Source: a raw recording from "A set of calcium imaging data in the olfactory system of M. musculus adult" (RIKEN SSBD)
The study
In vivo two-photon GCaMP imaging of the adult mouse olfactory system, covering sensory neuron cell bodies, their axon terminals in olfactory bulb glomeruli, and mitral/tufted (M/T) cells. The experiments compare activity during nasal airflow and during odors at several dilutions.

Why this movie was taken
It is trial 3 at airflow rate 300 (probably mL/min) in field posterior2, one of repeated trials at rates 100, 200 and 300, which allow comparison across trials and rates. It shows M/T cell dendrites in glomeruli; the GCaMP variant and mouse genotype are not given. Both panels show the same 509 x 509 µm field (1.99 µm per pixel). Left, gray: fluorescence, fixed contrast, lightly smoothed. Right: dF/F against the mean of 0-9 s, blurred by 4 µm; black no change, red +30%, yellow +80%, white +150% or more, blue -25%, cyan -50%. There are 104 frames, 0.429 s apart (3-frame running mean), from 0.0 to 44.2 s of a 45 s recording. Airflow times were not recorded; an onset near 13 s is only inferred, and the offset is unknown. Motion and bleaching are uncorrected and detector offset is not subtracted. Single sniffs cannot be resolved; fast flicker or banding may be aliasing.

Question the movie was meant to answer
Does fluorescence in M/T cell dendrites change during nasal airflow, and if so where, when and in which direction?

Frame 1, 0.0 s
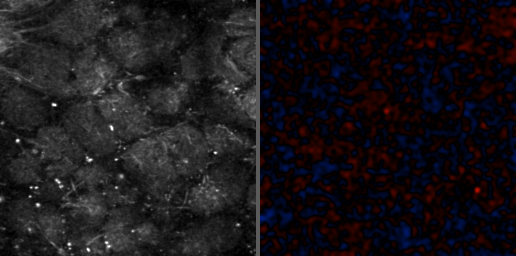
The M/T cells are near rest, with no glomerulus standing out as active. In the olfactory bulb, each M/T cell typically sends one apical dendrite into a single glomerulus, where it branches into a tuft. There it receives glutamate, directly or through other tufted cells, from sensory axons that mostly share one odorant receptor, while periglomerular and short-axon cells supply inhibition. Here the tufts pack into rounded, softly textured territories, from about 30 to 180 µm across, separated by darker gaps that probably hold juxtaglomerular cell bodies and vessels. Mouse glomeruli have a median diameter near 78 µm [PMC12686850], so the broadest territories may each hold more than one glomerulus. Brighter fibres crossing or skirting some territories are probably dendrite segments; the compact bright specks could be labelled debris or autofluorescent granules, and their brightness alone does not mean activity.

GCaMP reports calcium entering the tufts through voltage-gated channels and NMDA receptors. Many olfactory sensory neurons are thought to respond to air pressure as well as odorants [PMC5906445], so airflow alone might excite some glomeruli and, through local interneurons, suppress others. The trial tests which happens where.

For now, dF/F is a fine mosaic of small rises and dips that does not follow glomerular outlines, mostly detection noise perhaps mixed with weak spontaneous activity. This frame contributes to its own 0-9 s baseline, so it cannot reveal the tonic firing level.

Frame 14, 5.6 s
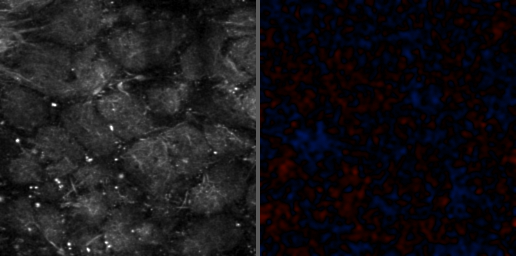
The M/T tufts are not entirely quiet at rest: a few glomeruli fluctuate weakly and separately. The clearest case is a small tuft in the cluster toward the left of the field. Its calcium signal rises faintly by 3.9 s, reaches about +10% (+15% at its strongest point) at 4.7 s and is gone by 5.6 s. Others take their own turns: a small tuft beneath the lower cluster rises by about 7% at 1.7-2.1 s and sits about 5% low at 3.4-3.9 s, just as the tuft with bright, branching dendrites at the lower right rises by about 5%. Each change fills a compact patch of tuft rather than the whole field, so motion or a general brightness change explains it poorly. They probably reflect brief shared bursts; in other work, gap junctions, glutamate spillover and bursting external tufted cells synchronise the cells of one glomerulus.

The larger territory beside the first tuft is about 4% raised at 0.9-1.7 s and 4% low at 5.6 s. That dip may simply be lower spontaneous drive, since the earlier rise is part of its baseline; inhibition is possible but not shown.

No field-wide or sustained response appears, as expected if airflow starts near 13 s. These fluctuations set the size a later airflow response must exceed.

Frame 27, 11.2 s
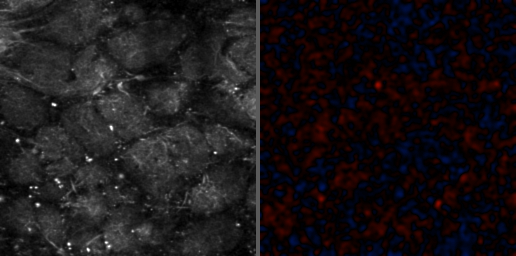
The M/T tufts are still firing spontaneously and independently, with no sign yet of an airflow response. The small tuft just off the centre of the field goes from slightly low at 5.6 s to about +5% at 6.9 s and stays weakly raised to about 10.3 s. The small tuft beneath the lower cluster rises again, by about 6%, at 6.4-6.9 s, and a tuft near the far edge does so at 7.3-8.2 s. The tuft with bright, branching dendrites, slightly low at 5.6 s, begins to rise patchily at 9.4-9.9 s, reaches about +5-10% at 10.3 s and has faded by 11.2 s. This staggering suggests local excitation within each glomerulus, perhaps from bursting external tufted cells, rather than a shared input; the tissue has moved by far less than a micrometre, so motion can add little.

The larger territory in the left cluster stays slightly low on and off until about 10.3 s, then recovers. Since this precedes the inferred onset, it probably reflects waning spontaneous drive rather than airflow-evoked inhibition.

At 11.2 s the faint, diffuse rise does not follow glomerular borders, and a point-like spot on a bright fibre could be slight motion or a local calcium change.

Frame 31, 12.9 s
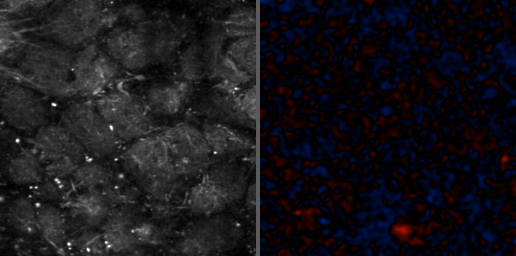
One small tuft near the edge of the field, beside the lower cluster, is now the most active, and the cells next to it are growing quieter. Its calcium signal strengthens from about +10% at 11.6 s to +13% at 12.0 s and +16% at 12.9 s, peaking above +20% at one point, with a weaker extension on one side. It has outlasted the brief peaks of the earlier bursts, so its M/T cells probably share continuing excitatory drive. The same tuft rose by about 7% near 2 s and again near 7 s, which favours a stronger round of its own spontaneous bursting.

The neighbouring territory dips by about 3-5% from 12.0 to 12.9 s. Short-axon and periglomerular cells could produce such lateral inhibition, but reduced spontaneous drive might contribute.

Most other tufts stay near baseline, and the diffuse rise seen at 11.2 s has faded. The running mean blurs onset by about one frame and the airflow time is only inferred, so a first airflow response cannot be excluded here.

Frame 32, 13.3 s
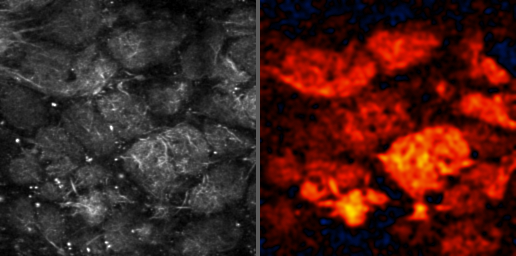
Airflow has very probably begun: within one frame, M/T tufts across about half of the field take up calcium together. The large territory just off the centre rises about +40% on average and +55% along its main branching dendrites, which now stand out, and the brightest tuft of the lower cluster reaches about +65-70%. Several others rise roughly +20-35%, some barely at all. The signal follows glomerular borders while most gaps change by only a few per cent, so motion or a general brightness change cannot explain it. The synchrony points to a shared input, probably pressure-sensitive or residual-odour-driven sensory axons, and the unequal rises to differences in that input or in local inhibition. Other trials of this field start in the same frame, as an externally timed stimulus would.

The small tuft active at 12.9 s does not join the surge: it only slips from about +16% to +13%. Its rise was therefore probably a spontaneous burst rather than the first airflow response. Slight dips near the field edges remain too weak to call suppression. The running mean probably understates this first rise.

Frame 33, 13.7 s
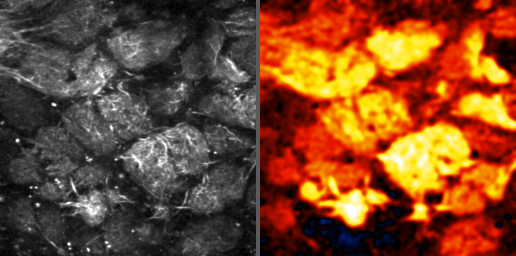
The airflow response is still building, and M/T tufts that had barely joined in are now strongly active. The large territory just off the centre reaches about +100% and the brightest lower-cluster tuft about +140%. The two adjoining tufts between the large territory and the broad one above them climb from about +18% to +67%, a steeper proportional gain than in the large territory. They may receive later or slower-building drive, although the running mean can turn an abrupt step into a ramp. Continued sensory input plus glutamate spillover and external tufted cell bursting probably recruit more of each tuft.

The response remains selective: a territory near the left edge reaches only about +7% beside strongly active neighbours, probably for lack of sensory drive or because inhibition balances it. Below the brightest lower-cluster tuft, a patch now dips by about 4% but coherently, and the small tuft that was bursting before onset falls from about +13% to +3%. Lateral inhibition could do both, though less excitatory drive would look the same. Most dips along the upper edge have become rises, so they were not lasting suppression. Out-of-focus dendrites probably contribute to the fainter rises in the gaps.

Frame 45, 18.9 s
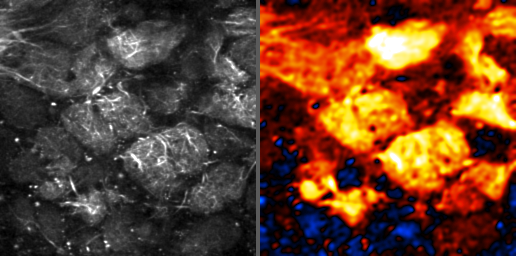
The M/T tufts peak early and then settle into a lower, sustained response, while some glomeruli respond only briefly or fall below baseline. By 14.6 s most strongly driven tufts reach about +135-150%, where the display saturates and hides the strongest. The decline then differs by glomerulus: the broad territory at the upper left drops to about +45% by 18.9 s, whereas its compact neighbour stays near +135% and the large central territory near +75%, its main dendrites near +125%. The tuft just below the left-edge territory and the branched one at the lower right were strongly excited too, at about +65% and +85%, but keep only about +20-25%. Persistence over several seconds implies continuing drive; sensory adaptation and presynaptic or feedback inhibition probably set each rate of decline.

The tuft beside the large territory peaks near +35% at 14.2 s and is back at baseline by 17.6-18.9 s. A small tuft above the lower cluster truly reverses, from about +50% at 14.2 s to below baseline by 16.3 s. Beneath that cluster the dip spreads to about -10 to -15% by 15.0 s and takes in the tuft that burst before onset and the inner of two tufts near the lower left corner. This glomerulus-bounded suppression outlasts correction for the 1-2 µm tissue drift. Lateral inhibition through short-axon and periglomerular cells could cause it, but odour imaging found that M/T suppression usually accompanies reduced glutamate input [PMC8059884], so lost tonic drive is as likely.

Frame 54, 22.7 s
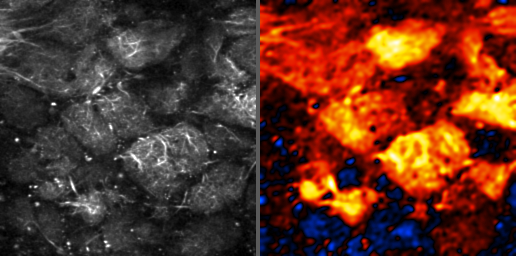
The M/T tufts are still being driven, but the response is changing at a different rate in each glomerulus. The two adjoining tufts above the large territory have parted: the one nearer the centre of the field falls from about +65% to +30%, while its neighbour holds near +60%. Such a sharp divide argues against bleaching or a uniform focus change and fits separate glomeruli with their own sensory adaptation or inhibition. The compact upper tuft fades from about +135% to +90%. The triangular tuft at the edge declines only modestly in its main part, while its outer end climbs in steps from about +25% to +60%. That opposite course marks the outer end as probably a separate glomerulus, with a drive that builds during airflow.

The large territory dips until about 20.6 s and partly recovers by 21.5-22.3 s, with parallel changes in the compact tuft and lower cluster. Other trials at this rate show similar waves, and the sideways drift is steady here, so a shared breathing- or airflow-linked input, perhaps aliased by slow sampling, explains them better than focus drift. The rebound suggests that airflow continues.

The tuft beside the large territory dips to only about -5% around 20.6-21.5 s. The deeper dip below the lower cluster persists at about -6 to -15%, consistent with sustained inhibition or reduced drive.

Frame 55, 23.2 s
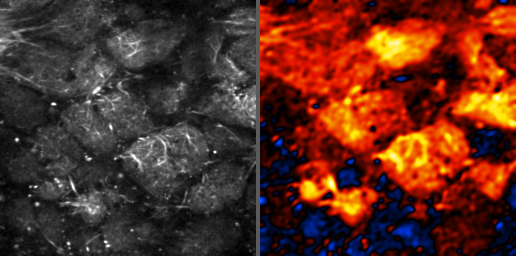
The M/T tufts lose a little calcium together, ending the partial recovery seen at 21.5-22.3 s. In the large territory, the fine tuft between the main branches and the thicker dendrites both lose about a fifth of their signal in this frame, the thick ones from about +100% to +85%. The equal fractional loss suggests that one fall in drive is shared by the whole territory; the thick branches stay brighter because they started higher, perhaps with less out-of-focus background. The compact upper tuft, both parts of the triangular edge tuft and the lower cluster fade too, by roughly a tenth to a fifth, which suggests that a shared input has weakened.

The drop is about the size of the earlier waxing and waning, so it could be another such dip or the first sign of airflow ending; one frame cannot decide. The tuft beside the large territory has not rebounded, and its weak dip, about -4%, fills more of its outline. Whatever holds it down, inhibition or loss of drive, has therefore not lifted.

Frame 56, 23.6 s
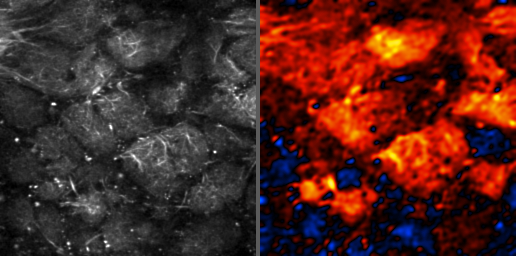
The M/T tufts are now losing calcium quickly and together, so the excitatory drive has probably dropped, perhaps because airflow is ending. The large territory's thick dendrites fall from about +85% to +60%, and both they and its fine tuft keep about half of their 22.7 s signal. This shared fraction points to one loss of drive rather than slower clearance from thick processes. The main part of the triangular edge tuft falls from about +75% to +50%, its outer end from about +45% to +30%, and the lower cluster fades too. Residual calcium, indicator decay and the running mean would make even an abrupt stop look gradual.

The tuft beside the large territory goes lower, to about -7%, and its dip now fills most of its outline. Inhibition may outlast the excitation, or this tuft may have lost a weak drive that partly masked it. Dimming from drift is an unlikely cause, because the tissue position is steady and the left-edge territory rises slightly, from about +3% to +8%. A rebound would still argue against airflow offset.

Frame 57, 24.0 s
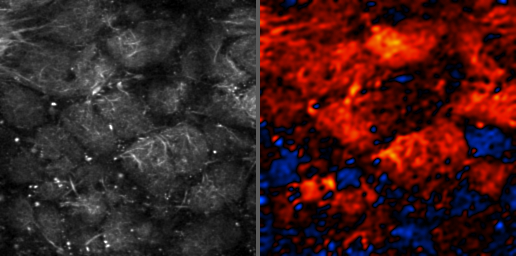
The M/T tufts have now lost calcium together for a third frame running, with no rebound, so airflow has probably stopped or weakened sharply. The large territory falls from about +30% to +17% (its thick dendrites from about +58% to +37%), the main part of the triangular edge tuft to about +28%, and the compact upper tuft from about +57% to +39%. Losing a third to nearly half of the response in 0.4 s is close to the speed at which many GCaMPs release calcium, so much of this tail may be residual calcium and indicator decay rather than continued firing. Thick and fine dendrites of the large territory again keep the same fraction, about a third, of their 22.7 s signal.

A few glomeruli are already moving the other way. The left-edge territory has climbed from about +3% to +12% since 23.2 s, and dendrite-rich tissue below the lower cluster from about -5% to +8%; the inner tuft near the lower left corner crosses from below baseline to slightly above it. These gains begin as the common drive falls, so they are probably tied to it.

The suppressed tuft beside the large territory is now low across its whole outline, at about -12%, while the small one above the lower cluster barely changes. Inhibition that outlasts excitation, or loss of a weak masking drive, could explain this.

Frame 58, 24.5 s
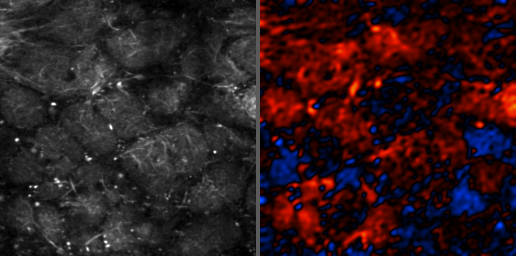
The M/T cells now diverge: the strongly driven tufts keep losing calcium while others gain it. The large territory falls from about +17% to +6%, its main branch barely standing out, and the compact upper tuft from about +39% to +18%, as expected if drive has stopped and residual calcium is clearing. The triangular edge tuft splits, its main part falling to about +13% while its outer end turns upward from about +24% to +37%.

Meanwhile the rounded territory at the left edge, two small tufts near the lower left corner and the patch below the lower cluster reach roughly +17-23%, with a dendrite below the cluster near +35%. Bleaching or uniform dimming cannot produce these rises. Other trials at this rate show them in the same places at the same time, so they are probably offset responses rather than chance bursts. Release from inhibition is a candidate; external tufted cells can rebound after short-axon cell inhibition [PMC7304284], and offset-excited neurons are known in this layer [PMC3578271].

Suppression also shifts: the branched tuft at the lower right now dips to about -14%, the one beside the large territory stays near -13%, and the dip below the lower cluster weakens. Both deepened as airflow drive was lost, which fits an after-inhibition or a withdrawn excitation.

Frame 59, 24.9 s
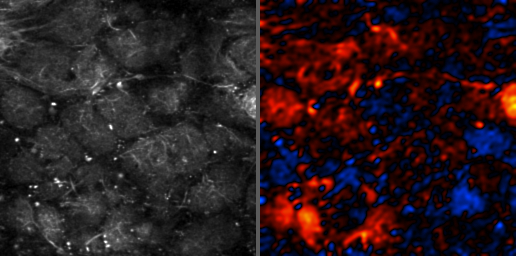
The M/T cells diverge further: the late-activated tufts strengthen as the airflow-driven ones finish decaying. Of the two small tufts near the lower left corner, the inner one, which had been suppressed during airflow, climbs from about +23% to +44% across most of its outline, and the outer one to about +26%. The patch below the lower cluster also strengthens along a dendrite, to about +50%, while the left-edge territory levels off near +20%. Growth over successive frames fits an offset response, by release from inhibition or external tufted cell rebound.

The outer end of the triangular tuft rises from about +37% to +58% while the rest fades to +7%. This opposite movement within one outline again indicates a separate glomerulus, one that was excited late in airflow, lost part of that drive and is now driven anew.

The large territory is patchy and near baseline, so its residual calcium has mostly cleared. One of the two tufts above it slips about 4% below baseline, whereas its neighbour stays weakly raised. The tuft beside the large territory and the branched one at the lower right remain low, at about -13% and -16%, so inhibition or reduced spontaneous drive probably persists there.

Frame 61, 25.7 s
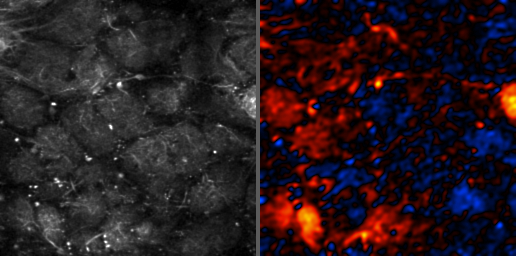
The M/T cells of one more glomerulus join the late activity. The tuft just below the left-edge territory, strongly excited at airflow onset and back at baseline by 24.5 s, is only faintly raised until 25.3 s, then reaches about +14% across most of its outline at 25.7 s. It is thus re-excited rather than recruited afresh, and its later start than the left-edge and lower-left tufts suggests a locally set delay, as if inhibition lifts or external tufted cells rebound at different times. The slightly low tuft farther down that edge drifts back toward baseline.

The inner lower-left tuft gains, to about +56%, and activity below the lower cluster spreads from its dendrite into surrounding tuft. There the small tuft suppressed throughout airflow crosses from about 0 to +16%. The outer end of the triangular tuft levels off near +67%, so these glomeruli probably have continuing drive rather than residual calcium.

The airflow-driven tufts keep fading. The large territory now sits around or just below baseline, and the low tuft above it dips to about -6%, from lingering inhibition or reduced spontaneous drive. The suppressed tuft beside the large territory recovers slightly, but the branched one stays low.

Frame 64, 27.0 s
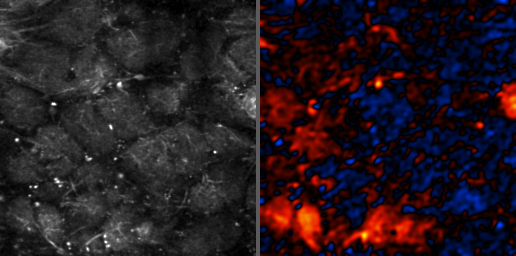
The late activity is now shifting between glomeruli rather than growing everywhere. Below the lower cluster, calcium spreads from the dendrite-rich patch into the adjoining small tuft, where the signal rises from about +16% to +28% by 27.0 s. That tuft was clearly suppressed during airflow. The outer lower-left tuft also gains slightly, to about +31%, while its inner neighbour slips from about +56% to +48% and the outer end of the triangular tuft weakens from about +67% to +43%. The left-edge territory fades to about +14%, and the tuft below it wavers near +13-16%. A shared offset signal could start all of these, with the staggered rises and declines set locally by release from inhibition or external tufted cell bursting.

Suppression is also uneven. The tuft beside the large territory returns toward baseline, at about -5%, and the branched one's dip becomes shallower, so inhibition there is probably lifting. The low tuft above the large territory stays near -6%, and the large territory settles about 3% below baseline; reduced drive after airflow could explain both, but bleaching or slight dimming may contribute.

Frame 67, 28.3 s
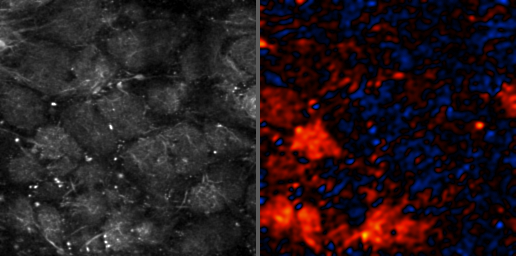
The M/T cells of the tuft just below the left-edge territory become more active again, while several other late-active glomeruli quieten. This tuft stays near +13-16% from 25.7 to 27.5 s, then climbs to about +21% at 27.9 s and +28% at 28.3 s across nearly its whole outline. Filling of the entire tuft within about two frames, with sharp borders, points to a shared increase in its cells' drive, perhaps by external tufted cells. A second, larger step fits repeated bursting or a slowly lifting inhibition better than one simple offset response.

The inner lower-left tuft slips to about +32%, and the outer end of the triangular tuft falls further, to about +22%. The outer lower-left tuft and the patch below the lower cluster hold near +35%.

The branched tuft returns to baseline, and the dip above the large territory becomes shallower. These recoveries suggest that inhibition is lifting or spontaneous drive returning, and they argue against bleaching as the main cause of those dips.

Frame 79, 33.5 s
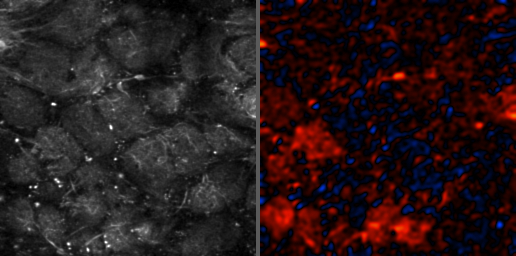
The late-active M/T tufts are winding down slowly and unevenly. The tuft just below the left-edge territory stays near +30% until about 30 s, then slides to about +16%, with no further burst, while the left-edge territory fades to about +8%. The inner lower-left tuft drops to about +13%, but its outer neighbour remains near +23%. These declines take seconds, whereas the airflow response lost a third or more of its calcium in 0.4 s, so residual calcium cannot explain them; some excitatory drive probably continues and wanes. This long tail favours a prolonged offset-related response, perhaps through release from inhibition, over repeated bursting alone.

Below the lower cluster, the dendrite-rich patch fades from about +35% to +23%, while the adjoining small tuft climbs to about +34% at 29.6-32.2 s and still holds near +27%, supporting separate glomerular drives. The outer end of the triangular tuft weakens to about +10% by 31-32 s, then regains a few per cent by 33.5 s, too little to tell from its ordinary fluctuations. The large territory stays near baseline, with little remaining suppression.

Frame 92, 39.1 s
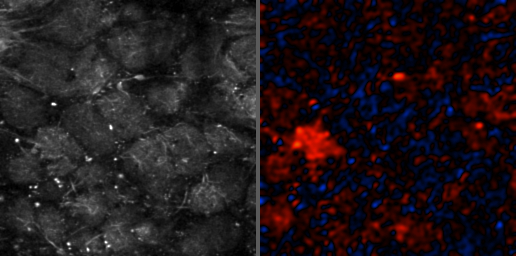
Most late-active M/T tufts are settling back toward baseline, but the one just below the left-edge territory is re-excited. Its calcium signal hovers near +15% from 33.5 to 37.3 s, rises to about +19% by 38.2 s and reaches +24% across nearly its whole outline at 39.1 s. Residual calcium or a simple decaying offset response cannot produce this rise. A slow, raised drive probably persists here, with shared bursts on top, perhaps from external tufted cells. Rebound alone looks less likely some 15 s after the probable offset.

The small tuft below the lower cluster falls quickest, from about +27% to +12% by 35.2 s, and is only patchily active at 39.1 s. The outer lower-left tuft declines more slowly, to about +13%, and its inner neighbour returns close to baseline. The triangular tuft's outer end fades to near baseline as well. These different time courses again suggest local control within each glomerulus.

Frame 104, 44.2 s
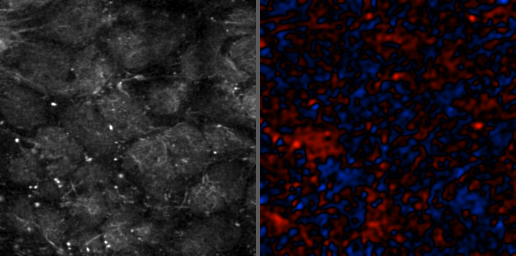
The M/T tufts end near rest, but a few glomeruli still fluctuate separately, so the network has not fully returned to its starting pattern. The tuft just below the left-edge territory falls from about +24% to +12% by 40.8 s, then wavers between about +11% and +15% to the end; this fits waning drive with small bursts on top. The small tuft below the lower cluster holds a weak revival of about +15-18% at 39.5-43.3 s and then fades, leaving about +10% in the dendrite-rich patch beside it, again as separate glomeruli would.

The small tuft above the lower cluster, the one suppressed during airflow, sinks gradually from about 42 s to -9%, and the branched tuft dips again, to about -7%, at 44.2 s. Lateral inhibition is possible, but no neighbour is becoming more active, so reduced spontaneous drive is at least as likely. The large territory ends at its starting level, so bleaching cannot account for much of what was seen.

Overall, airflow probably excited most responding glomeruli, suppressed a few and was followed by delayed activity in others. Other trials of this field at the same rate repeat that sequence, but airflow times were not recorded, so the late activity's link to airflow offset remains inferred.

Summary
In each glomerulus, M/T cell tufts integrate sensory-axon and tufted-cell excitation with inhibition from periglomerular and short-axon cells; GCaMP reports the resulting calcium. Before 13 s the tufts showed only weak, separate fluctuations of about 5-20%, probably spontaneous bursts. At 13.3 s many glomeruli took up calcium together, and by 14.6 s the strongest reached about +135-150% or more. This shared but unequal rise probably reflects airflow-driven sensory input, mechanical or from residual odour. The response then settled at a lower level, with a different decline in each glomerulus: some kept +60-135%, others responded only briefly, one built up late, and a few fell 5-15% below baseline through inhibition or loss of tonic drive. From 23.2 to 24.9 s the driven tufts lost calcium together, suggesting that airflow stopped. As they fell, from about 23.6-24 s, another set became active, including tufts that had been suppressed; release from inhibition or external tufted cell rebound could explain this. That activity waned over about 15 s, with a small renewed rise at 39.1 s in one tuft, and most tufts were near baseline by 44.2 s.

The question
Largely answered. Fluorescence clearly changes, and mostly rises: 13.3-13.7 s shows glomerulus-bounded excitation in the large central territory, the upper territories, the triangular edge tuft and the lower cluster, lasting until about 23 s. Decreases are fewer and weaker: below the lower cluster (from 13.7 s, to about -15%) and above it (from 16.3 s, to about -10%) during airflow, and beside the large territory and in the branched tuft mainly at the end (about -13 to -16% at 24.5-25 s). A different set rises from about 24 s, clearest at 24.9-28.3 s. Three other trials at rate 300 reproduce the onset, the suppression and the late rises in the same glomeruli, and the suppression survives correction for 1-2 µm of tissue drift. Airflow times remain inferred, and receptor origin and sniff-locked firing cannot be determined.

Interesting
1. Delayed activity arises in tufts with little or no excitation late in airflow: the inner lower-left tuft and tissue below the lower cluster had been suppressed, while the outer lower-left tuft, the left-edge territory and the tuft below it had been excited and then faded. The outer end of the triangular tuft is the exception, already near +60%. This could be disinhibition or rebound, giving the bulb an airflow-off signal. Sure of the pattern, which repeats in all four trials; unsure of the cause. At rate 100, where the onset response is mostly brief, the inner lower-left tuft still surges near 24 s, which favours a true offset signal. Test: record airflow, vary its duration and block GABA receptors locally.

2. The tuft beside the large territory goes from about +35% at 14.2 s to baseline by 18 s, yet is lowest, about -13%, only after the common drive falls; the branched tuft undershoots likewise. An after-inhibition, or a sensory input that drops below its resting level, could do this; odour work links most M/T suppression to reduced glutamate [PMC8059884]. Fairly sure of the undershoot, unsure of the mechanism. Test: image glutamate or sensory terminals alongside the M/T tuft, and silence short-axon cells.

3. The tuft just below the left-edge territory stays raised by about 10-30% for most of the time after 25.7 s, with peaks near 28-30 s and at 39.1 s, so it may have a burst-prone local circuit left in a raised state. The raised state appears in all four trials at rate 300 and more weakly at rate 100, so airflow probably causes it; each rate-300 trial also has a small rise between about 37.8 and 39 s, so that peak may not be chance. Test: long no-airflow recordings, and external tufted cell recordings or silencing.

